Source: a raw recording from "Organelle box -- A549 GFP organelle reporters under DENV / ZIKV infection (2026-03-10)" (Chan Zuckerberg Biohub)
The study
Live A549 human lung adenocarcinoma cells, each well carrying one GFP-tagged organelle marker, were imaged in 3D every 6 h on a spinning-disk confocal in two uninfected wells, one Dengue-infected well and one Zika-infected well.

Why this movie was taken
It is one field of an uninfected control well (B2), one of 31 uninfected fields with this marker (wells A2, B2), for comparison with 16 Dengue and 16 Zika fields. It was not chosen for what it shows and may be uneventful. Left panel: GFP-tagged H2BC21, a chromatin marker, in grey, as a maximum projection that may not span the cells' whole depth; gamma 0.7, fixed contrast, brightest parts can saturate. Right panel: label-free phase of the same field, one plane, reconstructed from brightfield. Scale 0.353 µm per pixel. Only 4 frames, at 0, 6, 12 and 18 h after the first frame; cells can move, divide or detach unseen between them. No virus was added to this well. Filming began a few hours after virus was added to the infected wells. No correction for bleaching, drift or focus was added. Fields of one well may overlap and are not independent replicates.

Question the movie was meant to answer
Without virus, what do the number, position, shape and chromatin appearance of the nuclei, and the cells seen in phase, do over 18 h?

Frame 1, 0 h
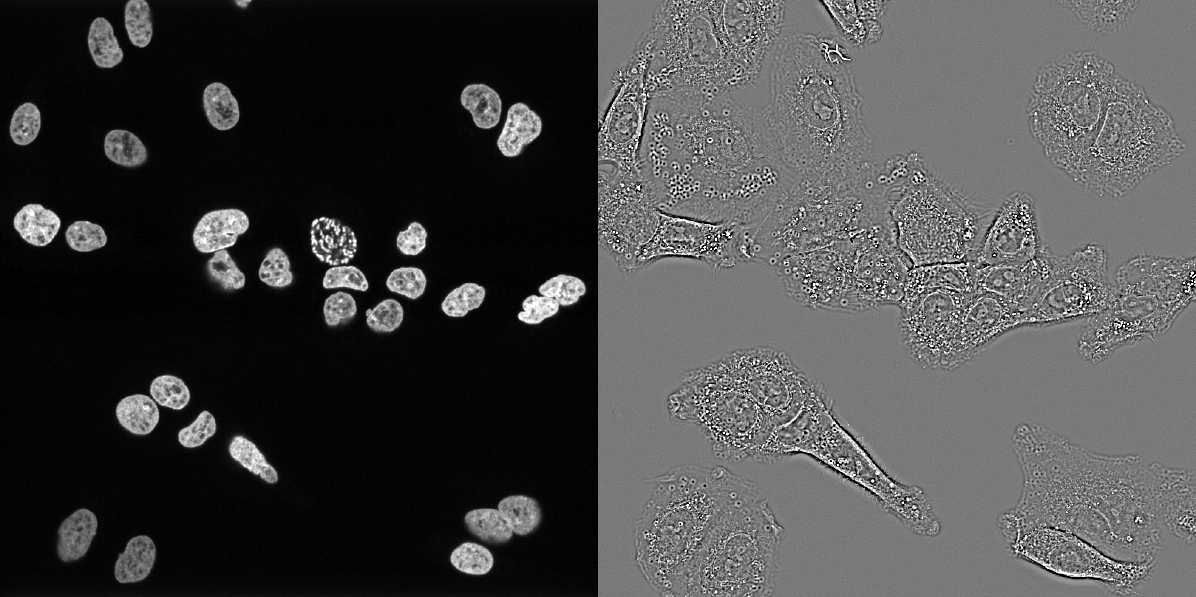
These are A549 cells, an epithelial line from a human lung adenocarcinoma, growing as small adherent islands with open substrate between them. GFP-H2BC21 is a core histone that assembles into nucleosomes, so its signal maps DNA packing: nucleoli exclude it and appear as dark holes, while compacted chromatin shines. With no virus present, this well asks how proliferation, migration and normal turnover alone alter the nuclei over 18 h, the baseline for judging Dengue and Zika.

The population looks healthy and is cycling. Nearly all of the roughly 30 nuclei are in interphase, smooth ovals or beans with finely mottled chromatin and clear nucleolar holes. One cell in the central island is entering mitosis: its chromatin has condensed into separate bright threads still confined to a rounded nuclear area, which fits late prophase. Apoptotic chromatin would more likely collapse into a few smooth, dense balls.

Some nuclei are lobed, and one carries a small bud or micronucleus, irregularities common in aneuploid cancer lines. In phase, most cells are flat and spread, some packed with round vesicles or droplets. One cell stretches away from its island, its nucleus elongated along the same axis, probably squeezed by the narrow cell body. Marker brightness varies between nuclei, probably reflecting expression level, DNA content and nuclear thickness.

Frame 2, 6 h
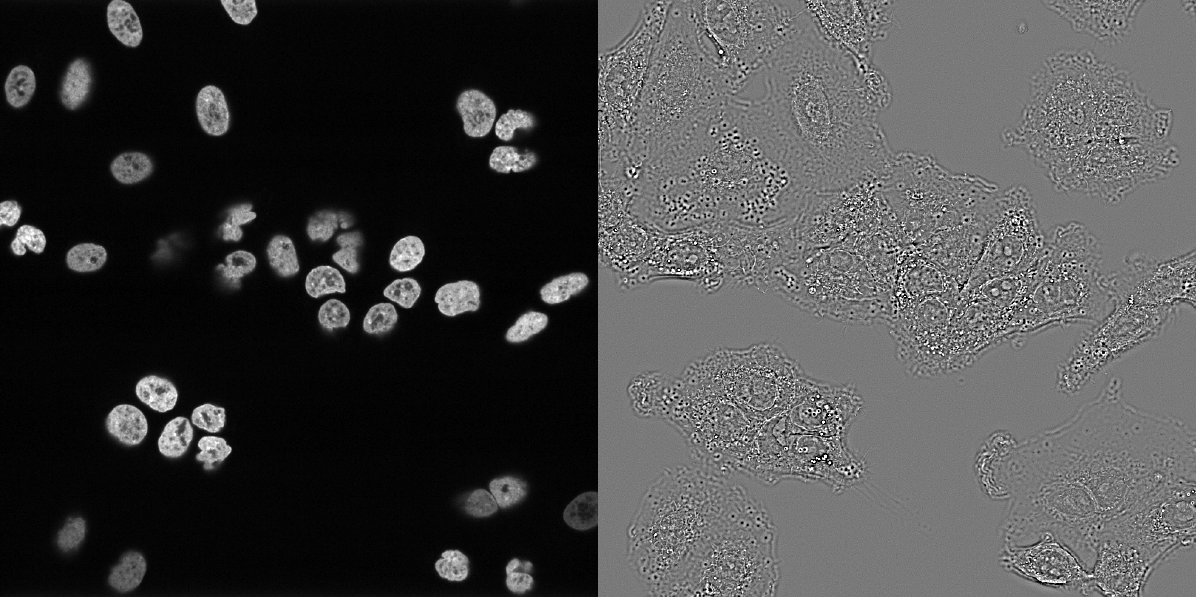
The population is proliferating: about 38 nuclei now lie where there were 30, and roughly two of the gain came in from the edges. The prophase cell has apparently completed mitosis, leaving two small, irregular nuclei in its place. Similar pairs stand where single nuclei were in the left, upper-right and lower-right groups, and probably one in the central island, where a blurred nucleus, likely out of focus, obscures lineage. About six divisions among 30 cells fits the mean of roughly 21 h between divisions measured elsewhere for A549 (PMC4964947).

The stretched cell has withdrawn its long process, leaving thin retraction fibres, and two small nuclei now sit by its island, so it very likely divided too.

Many new nuclei are folded and lobed, probably because their envelopes re-formed around clustered chromosomes and have not fully expanded. The median nuclear area has fallen from 166 to 144 µm², as expected when many nuclei are newly divided, although blurred nuclei may also measure small. The bright lobed pair at the right edge has become smooth ovals, so some lobing is transient; it may have marked a recent division, but that division was not seen. I see no clear apoptotic chromatin.

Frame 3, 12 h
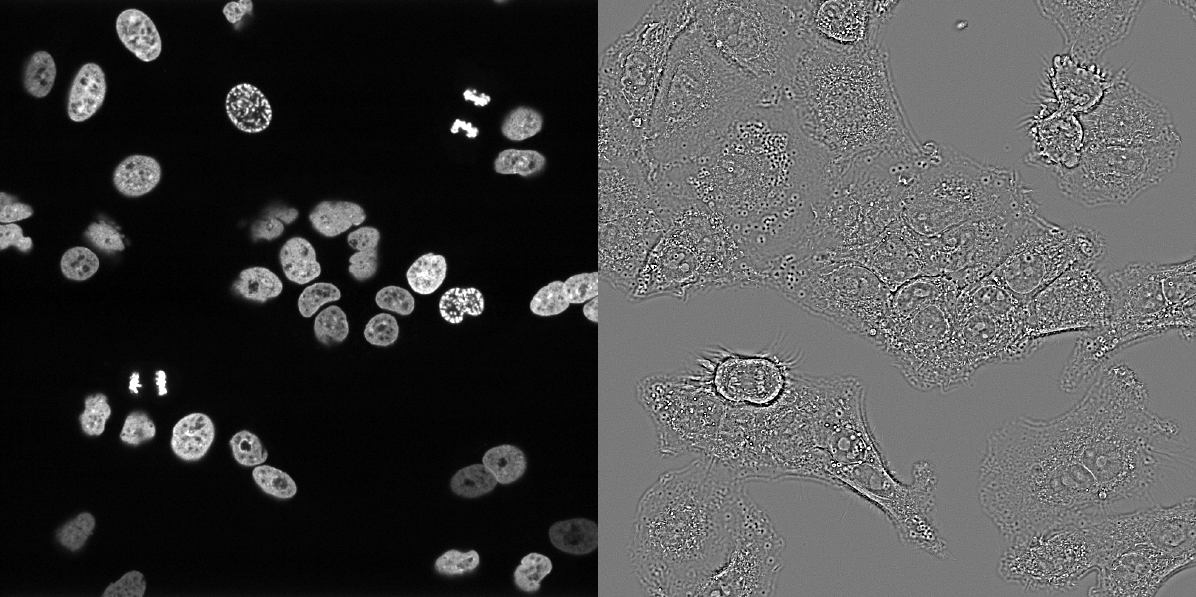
Proliferation continues, with four of roughly 40 cells now in mitosis. In the lower-left island, two compact chromatid sets face each other inside one rounded cell: anaphase. The upper-right dividing cell is further along, already pinched by a cleavage furrow into two blebbing halves. Retraction fibres around the lower-left cell mark where it let go of the substrate as it rounded. Two other nuclei, one in the upper island and a lobed one at the central island's right end, show punctate condensed chromatin within a nuclear outline, fitting prophase. One in ten is a small-sample snapshot, not a measured rate.

Another lower-left cell probably divided unseen, since five nuclei became five plus the anaphase cell. The island's two small, crumpled nuclei are now smoother ovals with clear nucleolar holes and have moved outward with an extending cell edge. The upper-right pair rounded out too, supporting post-mitotic nuclear expansion, although some central nuclei remain lobed. I see no clear apoptotic chromatin.

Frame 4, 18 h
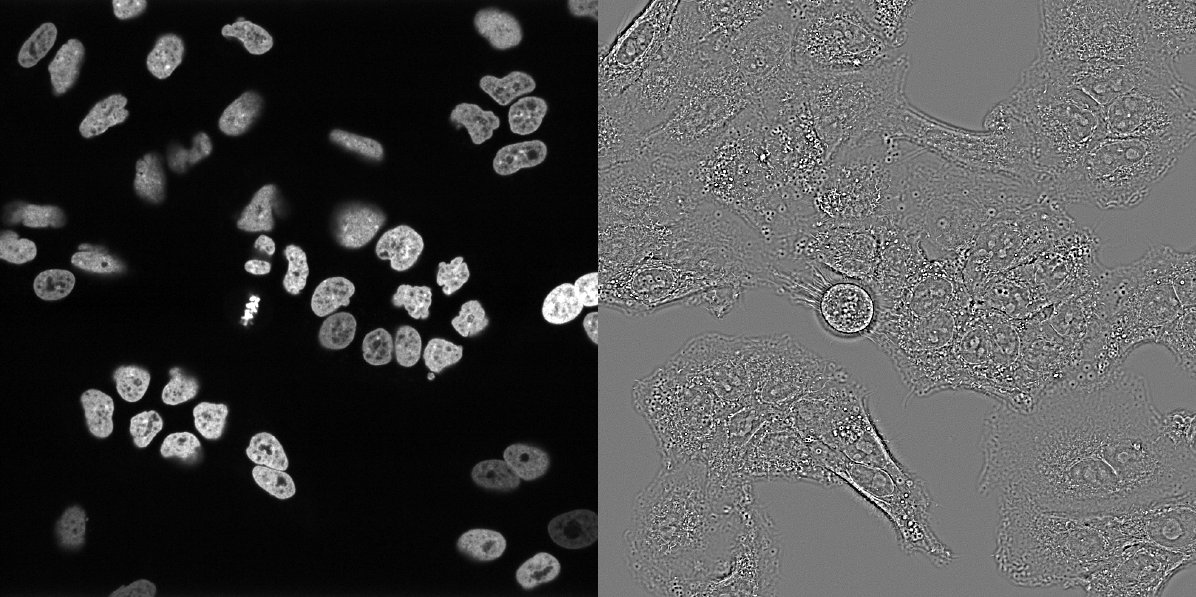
A burst of division has raised the count to just over 50 nuclei, from about 40 at 12 h and 30 at the start; at least two of the newcomers entered from the upper-right edges. The two separating cells have left interphase daughters. The upper-right divider has added two nuclei beside its neighbours, making four. The lower-left anaphase cell reattached, and its island now holds eight nuclei: six in its body and the pair in its process. The eighth probably came from the unseen division of the large bright nucleus now missing there.

Both condensed nuclei are gone too. Four small, crumpled nuclei of about 135 to 155 µm² fill the central island's right end, which supports prophase there and needs a second division, probably of a neighbour. One has a tiny chromatin body beside it, probably a micronucleus from a missegregated chromosome. In the upper island, the vesicle-laden cell has probably divided unseen: its round bodies now form two main clusters beside separate nuclei, as if shared between daughters. Another cell is in metaphase at the central island's left edge, its plate seen edge-on in a rounded cell held by retraction fibres.

An elongated cell, its nucleus stretched along the same axis, now bridges the upper groups. It may be a daughter of the upper prophase cell, so division, spreading and perhaps migration are closing gaps. I see no clear apoptotic chromatin. Lobed nuclei, a micronucleus and rounding therefore occur here without virus.

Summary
Uninfected A549 cells grow as adherent islands that expand by dividing and spreading. GFP-H2BC21 in nucleosomes follows their chromatin from interphase mottling with nucleolar holes, through condensation and segregation, to re-expansion.

At 0 h about 30 nuclei were present, one in late prophase. By 6 h there were about 38, and small, folded nuclei stood where that cell and several others had been. By 12 h the number had barely risen, but two of about 40 cells were separating their chromatids and two more looked prophase-like. By 18 h just over 50 nuclei were present, the separating cells had left interphase daughters, four small nuclei lay where one prophase-like nucleus had been, and another cell was in metaphase.

Dividing cells rounded on retraction fibres, and daughters were later found spread within their islands. In three daughter pairs followed from 6 to 12 h, each nucleus gained about 10 to 26% in area, probably as nuclear import and chromatin decondensation expanded it. Most became smoother, but the daughters of the first prophase cell still looked lobed at 12 h. By 18 h, spreading and an elongated bridging cell had narrowed gaps between islands.

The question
The movie answers the question clearly for this field, but only partly for the uninfected condition. Without virus, nuclear number rose about 1.7-fold, shown by all four frames, although some cells entered from the edges. The rise was uneven, with most of it before 6 h and after 12 h. Nuclei shifted as islands divided and spread. Most were ovals with nucleolar holes. Folded nuclei at 6 and 18 h mostly fit recent division, and condensed chromatin at 0, 12 and 18 h fits mitosis. Phase showed rounding, spreading and process retraction, with no clear apoptosis. Six-hour gaps hide most divisions and could miss brief deaths, while some nuclei were blurred. One field cannot give well-to-well variation or establish a virus effect.

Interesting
1. Two nuclei in a large, flat lower-right cell sheet stay pressed together at all four times without dividing. They share a granular perinuclear zone, so this may be a binucleate cell after failed cytokinesis, perhaps arrested. Confidence is low to moderate. A bright line separates them in phase, but a similar line lay between two upper-right nuclei that later divided at different times. The nuclei also began equally bright, at the field median, then both faded, and by 12 to 18 h one carried about 1.6 to 1.8 times the other's marker intensity, which a shared cytoplasm would not readily explain; incomplete depth coverage might. A membrane dye, DNA quantification and EdU would test this.

2. The stretched lower-left cell withdrew its process by 6 h, leaving fibres. By 12 h, cells there, probably its daughters, had extended a process in nearly the same direction, and it persisted at 18 h. In other cells, daughters re-spread along retraction fibres into the mother's footprint, and oncogenic Ras can sever these fibres and weaken that memory (PMC7614879). That guidance may operate here. Confidence is low to moderate from one case. Frequent imaging with an integrin marker, and laser-cutting the fibres, would test it.

3. One upper-left cell is packed with round bodies that cluster by its nucleus at 12 h and lie in two main clusters beside separate nuclei at 18 h, so they were probably shared between daughters. They could be lipid droplets, vacuoles or lamellar bodies. Their presence is clear but their identity is unknown, the division was not seen, and focus may alter their contrast. BODIPY and LysoTracker staining would help, which matters because dengue and Zika viruses are known to exploit lipid droplets (PMC7662613).

